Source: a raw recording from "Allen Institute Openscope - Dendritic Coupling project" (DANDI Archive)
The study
Awake head-fixed mice, free to run on a wheel, watch Gabor sequences or natural movies whose learned patterns are violated in later sessions. A dual-beam two-photon mesoscope records two depths at once, to ask whether coupling between apical dendrites and cell bodies depends on how well visual input matches predictions.

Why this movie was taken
A natural-movie session with reversed (pattern-violating) playback. Female mouse 698808 (Rbp4-Cre;Camk2a-tTA;Ai93, 112 days), primary visual cortex, GCaMP6f in layer 5 pyramidal neurons (brighter when calcium rises). Left: nominal depth 1 µm, aimed at apical dendrites. Right: 349 µm, aimed at cell bodies. Contrast is fixed but set separately; bright cells may ghost at the same spot in the other panel. Movies, with 1 s blanks between: 'worms' forward then reversed 0.7-9.7 s; 'Touch of Evil' forward then reversed 10.7-19.7 s; 'flower' reversed then forward 20.7-29.7 s, forward 30.7-39.7 s, reversed 40.7-49.7 s. Mean running speed is 0-2 cm/s, except 3-4 cm/s at 42.5-47.5 s. Motion-corrected and denoised; 3 raw frames (9.5 Hz) averaged per frame, about 0.31 s apart; 50.11 s excerpt; scale not recorded.

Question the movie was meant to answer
Does activity in either plane change with movie onset, playback direction, blanks or running, and do the two planes change together?

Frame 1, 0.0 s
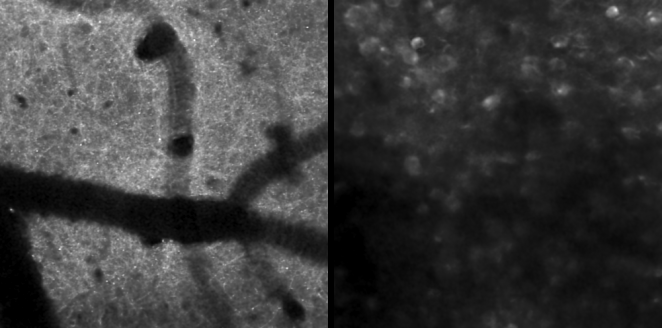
Layer 5 pyramidal neurons span this piece of primary visual cortex. Their cell bodies sit deep and send apical dendrites up to layer 1, where the tufts branch. In other work, basal and perisomatic dendrites receive much of the feedforward visual drive, while tufts receive feedback from higher areas, and dendritic calcium spikes can link the two compartments. The experiment asks whether that link changes when a familiar movie is played against expectation.

In the superficial plane, labelled processes form a dense, finely speckled felt, probably mostly tuft dendrites, too fine to assign to individual cells. Unlabelled blood vessels cut through it: broad pial trunks with branches, and small gaps where smaller vessels probably pass through the plane. In the deep plane, scattered somata appear, several as rings because GCaMP6f is largely kept out of the nucleus. The deep signal fades across the half lying under the large trunks, probably partly because blood absorbs and scatters light, so dimness there does not mean silence.

The mouse is nearly still, about 0.7 s before the first movie. A few somata outshine their neighbours, but one frame cannot separate recent spiking from high resting calcium or strong expression. This is the pre-stimulus reference, with no coordinated event evident.

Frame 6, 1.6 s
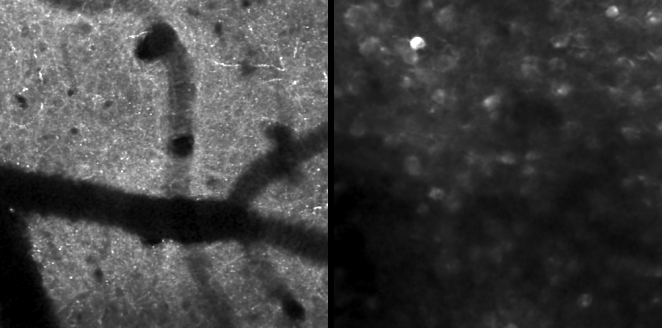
Soon after the first movie begins, a sparse subset of layer 5 neurons becomes active in both compartments, on top of a faint, widespread rise. At 0.9 s, just after onset, the tuft felt shows no lit branch apart from an isolated spot; by 1.3 s several long, branching processes and many scattered puncta light up, and they persist at 1.6 s. Calcium rising along whole branches suggests dendritic spikes or back-propagating action potentials invading the tuft, rather than isolated synaptic inputs, while the puncta could be spines, crossing dendrites or axonal boutons.

In the deep plane, one already bright soma climbs by 1.3 s and flares at 1.6 s, probably from a burst of spikes. Two dimmer cells also appear, including in the shaded half, but most somata barely change. The diffuse signal between cells rises with them by a few percent in both planes, while the vessel lumen stays dark, so it is not stray screen light; it probably sums many weakly active, unresolved processes.

Both planes start within the same frame, so neither leads, and nothing traces these branches to these somata. Running is minimal, so the timing favours a visual response, though one onset cannot exclude coincidence.

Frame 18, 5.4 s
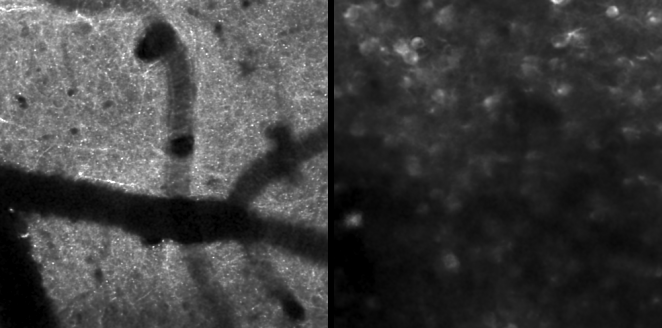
The layer 5 population passes through a lull and then recruits a largely different subset of neurons. The soma that flared earlier stays bright to 2.8 s, then falls close to its resting ring by 4.1 s. GCaMP6f decays within a few hundred milliseconds, so this cell probably kept spiking for about a second and then stopped. A few other somata brighten at 2.2 s and fade by 3.5 s, while most of the early tuft branches have already dimmed by 2.2 s.

At 4.7 s both compartments rise again: new tuft branches light up while a soma cluster beside the now-quiet cell flares, and another cell shows bright radiating processes, probably its proximal dendrites. By 5.4 s the cluster is dimming, other tuft segments have joined, and two somata appear in the shaded half.

The planes therefore share episodes, though cell-by-cell coupling remains untested. Changing image content could select successive subsets, as could spontaneous activity. If playback reverses midway, near 5.2 s, the 4.7 s rise precedes it.

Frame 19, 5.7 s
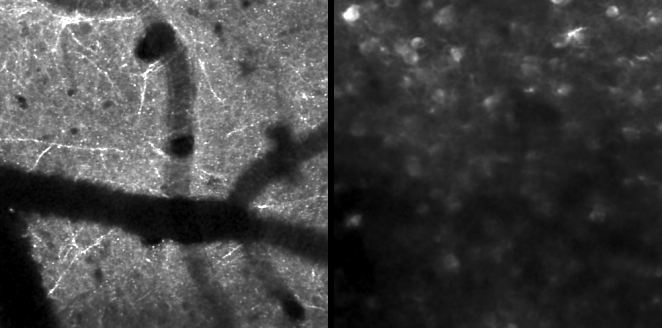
Several layer 5 tufts are recruited almost together, the most widespread superficial event so far. Within one 0.31 s frame, long dendrites light up on both sides of the large trunk vessel, including forks whose arms brighten together. That favours dendritic calcium spikes or back-propagating action potentials spreading through branches over scattered synaptic input. The surrounding felt brightens too, by about 2%, as does the background between deep somata, while the vessel lumen stays dark; many unresolved processes probably join weakly. The branch along the vessel wall that was bright at 5.4 s has already faded.

In the deep plane, one soma flares strongly, the cell with radiating processes brightens, and another soma rises, while the earlier cluster keeps dimming. The planes rise together again, but the sparse deep response cannot be matched to particular tufts; some parent somata may lie outside the plane or field.

If playback reverses near 5.2 s, this comes about half a second later. Reversed motion could therefore contribute, as could image content or spontaneous activity; running is minimal.

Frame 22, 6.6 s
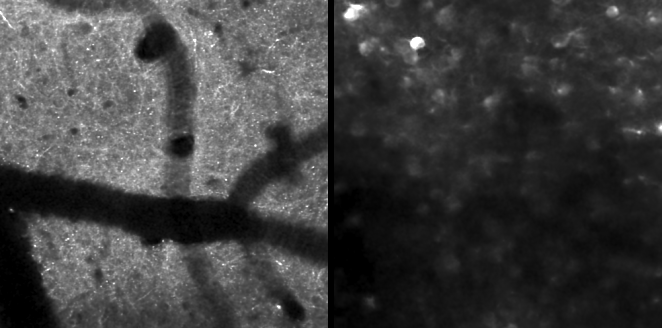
The tuft event was brief, and it ends while a few layer 5 cell bodies are still becoming active, so the two planes now part ways. Many branches stay bright at 6.0 s, but most have dimmed sharply by 6.3 s and sunk into the felt by 6.6 s. That is about what GCaMP6f decay allows after a short burst of dendritic spikes without sustained drive. Branches do not fade in step: one long dendrite dims by 6.0 s while an oblique segment apparently meeting it brightens, so this apparent fork may be two crossing dendrites or branches with independent signals.

In the deep plane, the cell with radiating processes dims by 6.3 s, roughly with the tufts. The soma that flared at 1.6 s, quiet since about 4 s, then fires again: it starts up at 6.0 s, flares at 6.3 s and stays bright. A cell at the field edge lights up along with a nearby process, and the strongly active soma from 5.7 s is still bright. Only a few short tuft segments are bright at 6.6 s. Somatic spiking may not be invading these cells' tufts, or their tufts may lie out of view.

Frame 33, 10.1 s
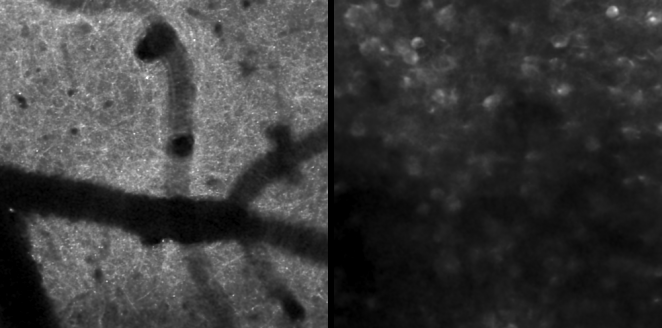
Layer 5 activity becomes sparse late in the movie, and the two planes only loosely follow each other. The deep soma still bright at 6.6 s dims by 7.2-7.6 s, flares again at 7.9-8.2 s, then falls close to its resting ring by 10.1 s. That rebound suggests a further bout of spiking rather than slow indicator decay. The tuft felt stays mostly quiet during it, weakening any simple rule that strong somatic firing brings widespread tuft activity, though this cell's own tuft may lie out of view.

A few short tuft branches light up at 8.8 s, still glow at 9.1 s as an irregular patch of probable soma and processes and a field-edge cell brighten, and are gone by 9.5 s, when a cluster neighbour brightens too. Nothing links those branches to these cells.

At 10.1 s, in the blank, no branch is lit, most somata have dimmed, and the diffuse signal in both planes is back to its level before the movie. Lost visual drive probably contributes to this shared fall, but tufts and the main soma were already declining before the blank began near 9.7 s, and nothing lights up at offset.

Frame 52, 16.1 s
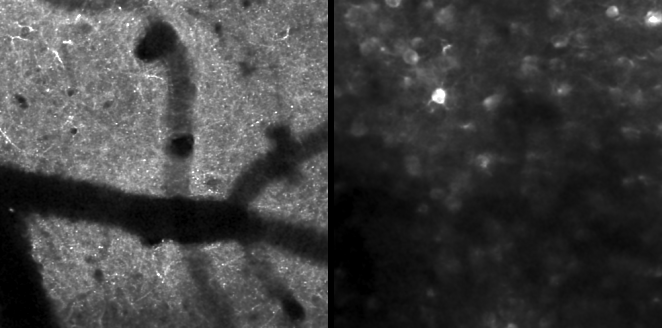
Layer 5 neurons pass through two large shared episodes in this movie, with somata firing over sparse tuft activity between them. Both planes are near quiet at 11.0-11.3 s; by 11.7 s, about 1.0 s after onset, tuft branches light up on both sides of the trunk vessel while several somata brighten, and by 12.0 s three in the shaded half are active. That confirms the dim region contains responsive cells.

Most of those branches fade by 12.3 s, as one elongated soma flares with a few short tuft segments. It peaks at 12.6-12.9 s and dims gradually to 15.1 s, longer than GCaMP6f decay alone would predict, so spiking probably tapered off. At 14.5 s a cluster soma and two others brighten together as one long, thin, beaded process lights for about a frame; the process could be a dendrite or an axon.

At 16.1 s a different set of tuft branches appears as another soma flares along with its proximal dendrites. If playback reverses near 15.2 s, this follows by under a second, as in the first movie. That hints at a response to reversal, but two coincidences cannot exclude image content or spontaneous activity.

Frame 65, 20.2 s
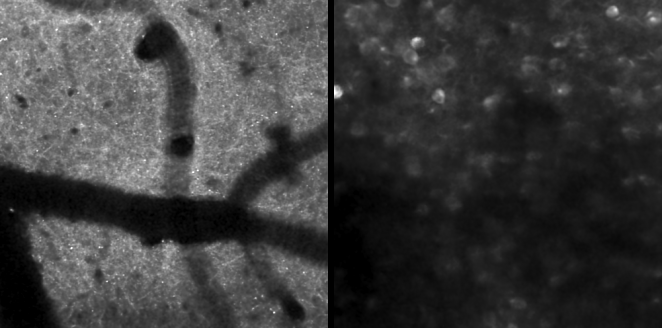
The same few layer 5 tuft branches now fire twice in about a second, alongside the same soma, the clearest hint so far of linked compartments. The superficial branch group and the long process at the field edge fade by 16.7 s and relight at 17.3 s, when the soma bright at 16.1 s peaks and more of its proximal dendrites light up. Other tufts active at 16.1 s, including those below the trunk vessel, do not return, so the second episode is selective. These branches could belong to that cell, or to neighbours sharing its input; two coincidences cannot decide.

The tufts are quiet again by 18.3 s, yet this soma stays bright, and a cluster neighbour flares. The soma then declines to near its ring by 20.2 s, probably through tapering spiking plus slow clearance of a large calcium load.

In the blank, two somata, one at the field edge, brighten under a quiet felt, so somatic activity does not require the movie; an offset response remains possible.

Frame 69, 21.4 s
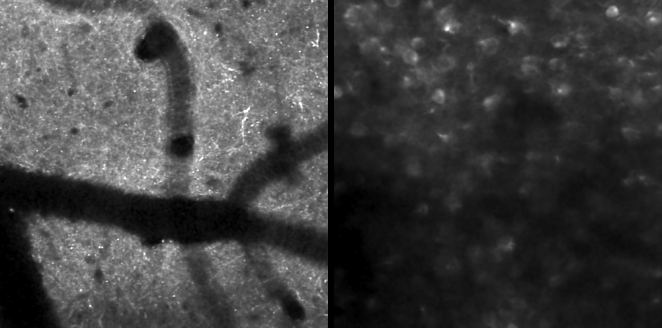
Layer 5 neurons join a new shared episode about 0.7 s after the third movie starts, this time in reverse. First the blank-period activity ends: the soma at the field edge and one in the cluster fade from 20.2 s to 20.8 s, about as fast as GCaMP6f decay allows once spiking stops. Both planes are then nearly quiet. At 21.1 s the diffuse signal in both planes steps up and a few tuft branches brighten faintly; by 21.4 s the branches flare, as two somata with bright proximal dendrites, a smaller cell or process, and a cell in the shaded half also light up. The brightest superficial and deep structures lie at different positions, so ghosting cannot explain the joint rise.

The tuft signal is concentrated on one side of the field, above the trunk vessel, probably reflecting a few cells. The diffuse rise is field-wide and spares the vessel lumen, so a broader population probably takes part weakly.

All three movie starts have now been followed by tuft activity within roughly 0.6-1.0 s, strengthening the case for an onset response. Because the earlier two began forward, onset alone may suffice, whatever the playback direction.

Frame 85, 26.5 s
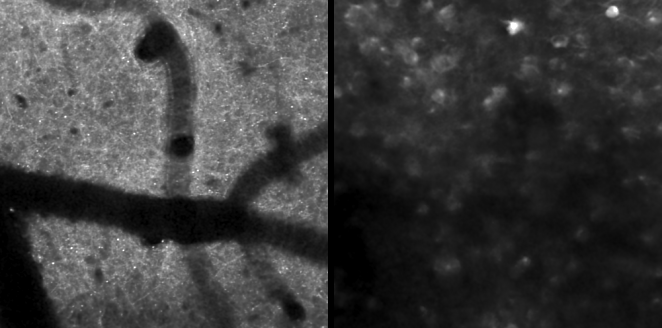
Layer 5 tufts join a second, larger episode mid-movie, then somata take over. The onset-related tufts are quiet by 22.4 s, when a soma in the shaded half flares. At 23.0 s tuft branches appear on both sides of the trunk vessel, and by 23.6 s more have joined. Several of these, above and below the trunk, are the branches lit at 11.7-12.0 s, and the same shaded-half soma brightens with them. This repeat, in a different movie, suggests those branches belong to that cell or to cells sharing its input. The tufts sink back by 24.3-24.9 s.

Somata begin rising together at 24.9 s. The cell with bright proximal dendrites, also active at 21.4 s, is strongly lit from 25.2 s and still bright at 26.5 s as most others dim, probably through continued spiking.

If playback turns forward near 25.2 s, the somatic rise starts before it, so the switch did not trigger it. A few thin tuft processes do light at 25.2 s, briefly and together with the somata rather than after a delay as at 5.7 and 16.1 s. Image content or internal activity could explain this episode.

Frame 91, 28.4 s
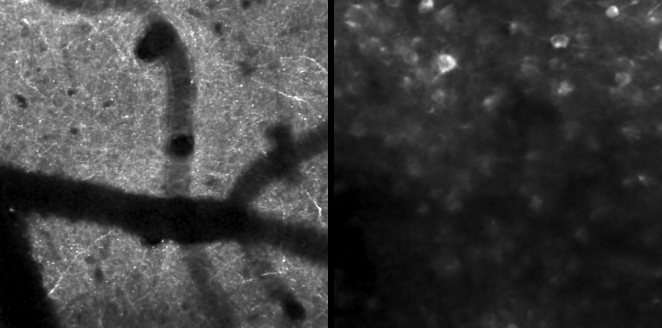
Layer 5 neurons move from isolated somatic firing to a new episode shared by both planes. The cell with bright proximal dendrites fades by 27.1-27.4 s, so its spiking has probably stopped. A soma at the field edge then lights up at 27.4 s and stays bright through 28.0 s while the tuft felt is nearly quiet, another case of somatic firing without visible tuft recruitment.

A short dendrite beside the branch vessel begins to brighten at 28.0 s. By 28.4 s it is bright, and long tuft branches have lit up on both sides of the trunk vessel. In that same 0.31 s step, a previously dim soma flares along with its proximal dendrites, and several other somata brighten. Such a fast rise suggests bursts of spikes in several cells, though no branch can be assigned to a soma.

This episode comes about 3 s after the presumed switch to forward playback and before the blank, with minimal running. A shared event therefore needs no onset or reversal, so image content or spontaneous activity could also explain the earlier ones.

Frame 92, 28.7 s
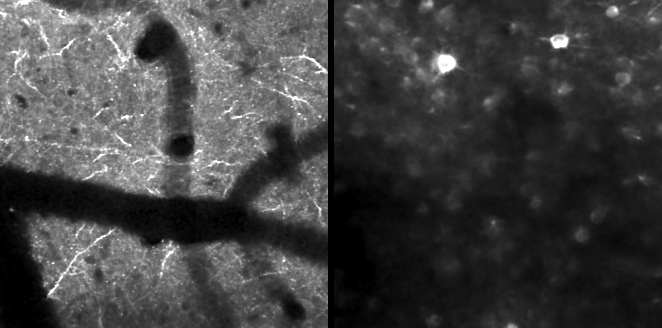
The shared layer 5 episode grows in both compartments within one 0.31 s step, from a few tuft branches to a widespread event. New branches light up across the superficial plane on both sides of the trunk vessel, while several from 28.4 s persist or brighten, including the long process below the trunk, which also fired at 5.7 s. The branch group seen at 12.0 and 23.6 s lights a third time, and the same shaded-half soma begins to rise with it, the most repeated pairing so far between particular branches and a particular cell. Calcium filling such lengths again favours dendritic spikes or back-propagating action potentials.

In the deep plane, the soma that flared at 28.4 s brightens further and a second, previously ring-like soma surges, both with brighter proximal dendrites, probably from high-frequency bursts. Most somata barely change, so recruitment is selective.

Layer 5 tufts spread widely, so a few strongly bursting cells could supply many branches, though some parent cells may lie out of view. Because the rise continues well after the presumed direction switch, with minimal running, image content or spontaneous activity remains likelier than the switch itself.

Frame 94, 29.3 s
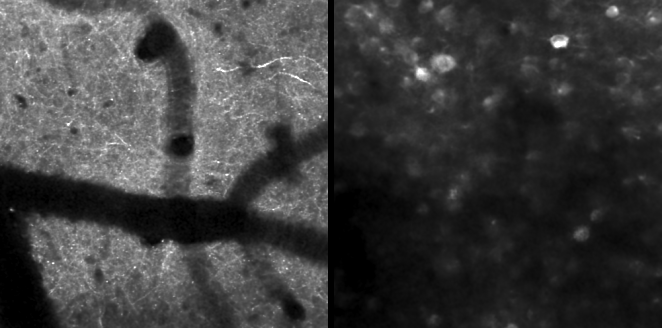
The widespread tuft event ends about as abruptly as it began, while a smaller set of layer 5 processes and cells takes over. Many branches are still bright at 29.0 s, but by 29.3 s most have sunk into the felt, including the long process below the trunk vessel. So many branches falling together fits one brief, shared bout of dendritic spiking followed by GCaMP6f decay.

The somata end their bouts separately. The brighter cluster soma is already dimming at 29.0 s and is close to a ring by 29.3 s, so its spiking probably slowed sharply, whereas the other strongly active soma dims only slightly and probably fires longer.

A cluster neighbour rises at 29.0 s and stays bright, as does one long dendrite near the field edge; a second, wavy process lights up only at 29.3 s. This timing match is suggestive but does not make them one cell. The collapse precedes the blank near 29.7 s, so movie offset did not cause it.

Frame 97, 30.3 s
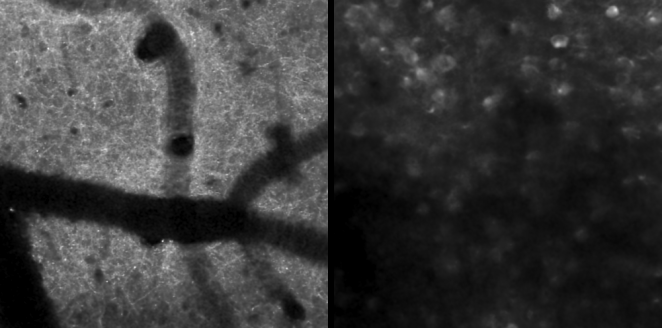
Layer 5 neurons finish the shared episode and enter the blank with no tuft branch lit. The long dendrite near the field edge has already dimmed at 29.6 s, just before the blank, and both it and the wavy process are lost in the felt by 29.9 s, so neither probably received further spikes.

The somata wind down more slowly. The strongly active cell, the cluster neighbour and the ring-like soma beside it dim step by step, and the shaded-half soma has nearly faded by 29.9 s. Thin dendrites clear calcium faster than large somata, so this lag need not mean extra spiking, though tapering firing could contribute. The episode itself began to end under the movie. The diffuse signal, however, keeps sinking through the blank in both planes, below its level at any earlier point, so lost visual drive probably withdraws weak, widespread activity as well.

One soma near the field edge, not evident at 29.6 s, brightens at 29.9 s and is already dimming at 30.3 s. As in the previous blank, a cell fires without visible tuft activity; one cell could be an offset response or spontaneous firing.

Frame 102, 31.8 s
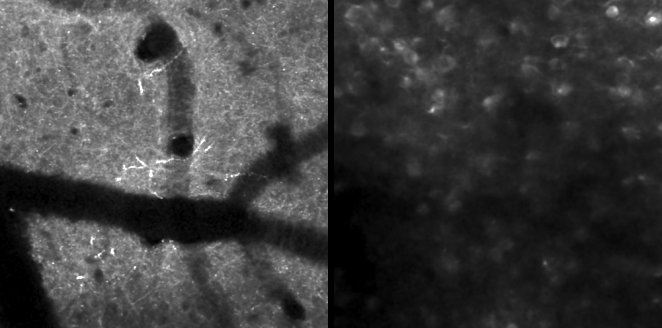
Layer 5 tufts again join a shared episode soon after a movie starts, now with 'flower' playing forward. No branch is lit through 31.2 s, though the diffuse signal in both planes begins to climb from 30.9-31.2 s. By 31.5 s, about 0.8 s after onset, branches on both sides of the trunk vessel begin to brighten, and by 31.8 s those same branches are strongly lit. Separate segments climbing together over two frames suggest repeated dendritic spikes or back-propagating bursts in a few cells.

In the deep plane, a field-edge soma flares at 31.8 s and a small spot appears in the shaded half. The tufts lead by about one frame, but no branch can be matched to either. A compact soma or proximal dendrite beside the cluster peaks at 30.9 s and then fades under quiet tufts; its rise at 30.6 s straddles onset, too early for a likely visual response.

All four movie starts, three forward and one reversed, now precede tuft activity by 0.6-1.0 s, and each brings the diffuse rise too. That favours onset over playback direction, although similar tuft episodes also occur mid-movie.

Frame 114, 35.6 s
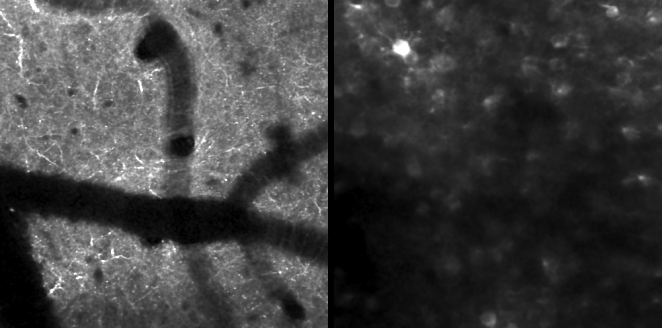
Layer 5 neurons let the onset-related episode lapse, stay nearly silent, then burst into a new one across both planes. The tuft branches lit at 31.8 s have mostly sunk into the felt by 32.5 s, with the field-edge soma dimming too, so the drive was brief. One soma toward the field edge is active at 34.4-35.0 s while only a few short dendrite segments glow, another bout with little visible tuft involvement.

Between 35.0 and 35.6 s, branches light up on both sides of the trunk vessel. In the deep plane, a ring-like cluster soma fills completely, its proximal dendrites bright, probably from an intense spike burst; two cells in the shaded half also brighten, but most somata do not. Some branches active at 31.8 s return, beside the branch vessel and below the trunk, suggesting that certain cells are re-recruited.

This comes about 4.9 s after onset, with playback listed as forward throughout and minimal running. Similarly timed events at 5.7 and 16.1 s therefore need not reflect reversal; scene content, a restart or spontaneous synchrony could suffice.

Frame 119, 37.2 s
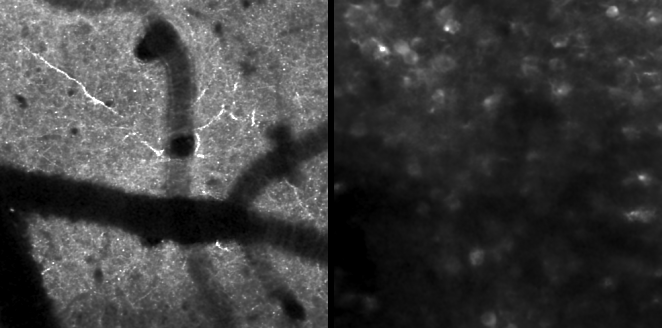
Layer 5 neurons finish one widespread shared episode and, within about a second, begin another with a largely different set of tufts. The first peaks at 35.9 s, when long, forked branches fill with calcium on both sides of the trunk vessel as a field-edge soma in the shaded half flares. Some branches are still bright at 36.2 s, but by 36.6 s most have sunk into the felt, consistent with a brief bout of dendritic spiking followed by indicator decay. The intensely active cluster soma dims stepwise to 37.2 s, a lag that fits slower clearance from a large soma, perhaps with tapering spikes.

A compact cell or proximal dendrite beside it rises at 36.6 s and peaks with adjoining processes at 36.9 s, while the tufts are nearly quiet. One long, straight dendrite is faint then; by 37.2 s it is strongly lit, along with branches around the branch vessel. Here deep activity leads, whereas tufts led at 31.8 s, so neither plane consistently comes first. With playback still forward, changing scene content or internally generated activity could select these successive groups.

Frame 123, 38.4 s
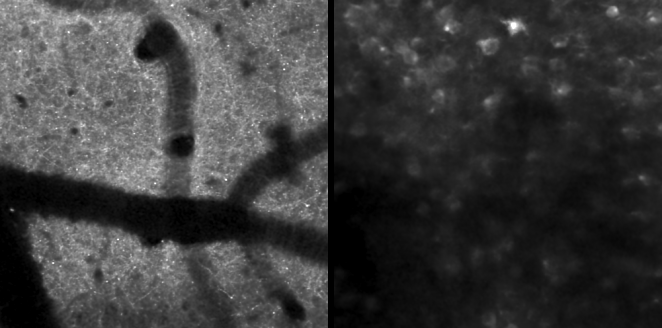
Layer 5 neurons end the tuft-rich episode within two frames, then two neighbouring somata fire under a silent felt. The long, straight dendrite and the branches around the branch vessel are clearly dimmer at 37.5 s and lost by 37.8 s, as expected if a short dendritic bout stopped and GCaMP6f decayed. The compact structure by the cluster, a shaded-half soma and a field-edge cell also fade, but another small cell, bright since 36.9 s, stays lit through 38.4 s, so the deep plane does not wind down as fully as the tufts.

A ring-like soma, barely brighter at 37.8 s, rises sharply by 38.1 s and is still bright, slightly less so, at 38.4 s. Its neighbour begins to brighten at 38.1 s and flares at 38.4 s with proximal dendrites lit, probably from a strong burst. No tuft branches have joined so far. Their tufts may lie out of view, or spikes may not be invading them: in mouse V1, somatic transients often fail to reach the tuft, probably when firing is slow (PMC6974354). Because forward playback continues, neither the blank nor a reversal explains this shift.

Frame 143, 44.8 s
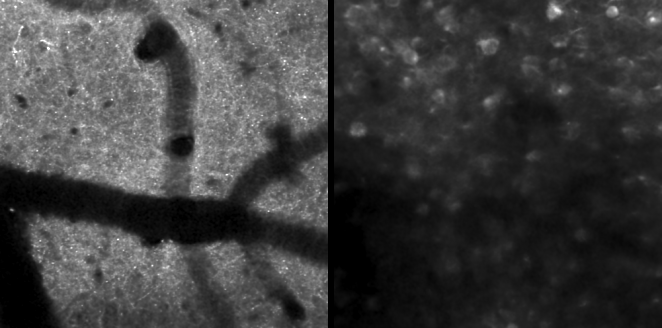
Layer 5 neurons join a tuft-rich episode that spans the start of the blank, fall quiet, then reactivate soon after reversed playback starts. At 39.4 s branches light on both sides of the trunk vessel as a shaded-half soma brightens and the earlier somatic pair dims; they peak at 39.7 s and one long dendrite lasts to 40.0 s, so the blank begins under active tufts. By 40.7 s both planes are near baseline, with the diffuse signal at its lowest so far.

That signal climbs again within about half a second of onset. At 41.6 s, about 0.9 s after it, long branches light up, mostly toward the branch vessel, while a field-edge soma flares. All five starts, three forward and two reversed, now precede tuft activity by about 0.6-1.0 s, further favouring onset over direction.

Slow running begins near 42.5 s without a general rise. The wavy process last lit at 29.3 s fires alone at 42.9-43.2 s, and by 43.8 s only one small cell is clearly active. The ring-like soma from 38.4 s peaks again near 44.4 s without its neighbour, with two other somata and a few tuft segments. If running raises gain here, as reported in mouse V1 (PMC6974354), the effect is not obvious at this low speed.

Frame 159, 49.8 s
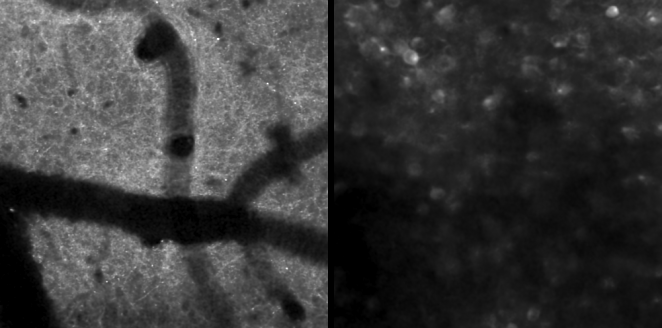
Layer 5 neurons spend the rest of reversed playback firing mainly at their somata, apart from one repeated tuft episode. The ring-like soma fades by 45.7 s, when a cell near the field edge is bright with a proximal dendrite. At 46.6 s the arching branches near the branch vessel that fired after onset at 41.6 s light again, with a branch below the trunk, and the same field-edge soma flares with them. The pairing suggests one cell's tuft and soma, or cells sharing input. It falls in the slow running bout, but the first firing did not.

At 47.3 s one cluster soma fires with a single long tuft branch. By 48.2 s its adjacent neighbour has taken over, with bright dendrites, a few other tuft segments and two shaded-half somata. That neighbour is still bright at 48.8 s under a nearly quiet felt. By 49.8 s it is almost back to its ring, too far for decay in the 0.1 s since the blank began, so its decline started under the movie.

Across the excerpt, a diffuse rise and tuft activity after each onset are the most consistent pattern, and the diffuse signal falls in blanks. Direction and slow running show no clear effect. The planes couple intermittently, in a few recurring pairs.

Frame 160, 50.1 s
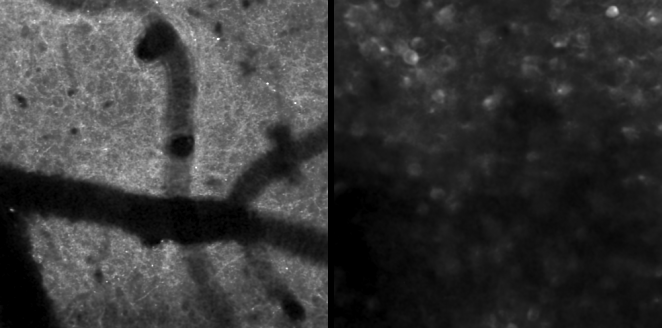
Layer 5 activity sinks to its lowest level of the excerpt in both planes, about 0.4 s into the blank. No tuft branch lights up; the few bright puncta hold steady, so they probably reflect strong expression or high resting calcium rather than new input. In the deep plane, the cluster soma and a small bright process or cell beside it dim, consistent with the last of their calcium being cleared after spiking under the movie. One soma near the field edge stays bright without flaring, as it has at rest, so brightness alone does not mark it as active.

Nothing switches on at offset so far, but the diffuse signal between branches and between somata falls together by a few percent, continuing a decline that began shortly before the movie ended. Withdrawal of visual drive could speed that fall, and a slow overall dimming may lower its floor. The excerpt ends too early to exclude a later offset response: tuft activity after movie starts took 0.6-1.0 s to appear. The shared quiet fits low drive to both compartments, but says little about cell-level coupling, which needs activity to be tested.

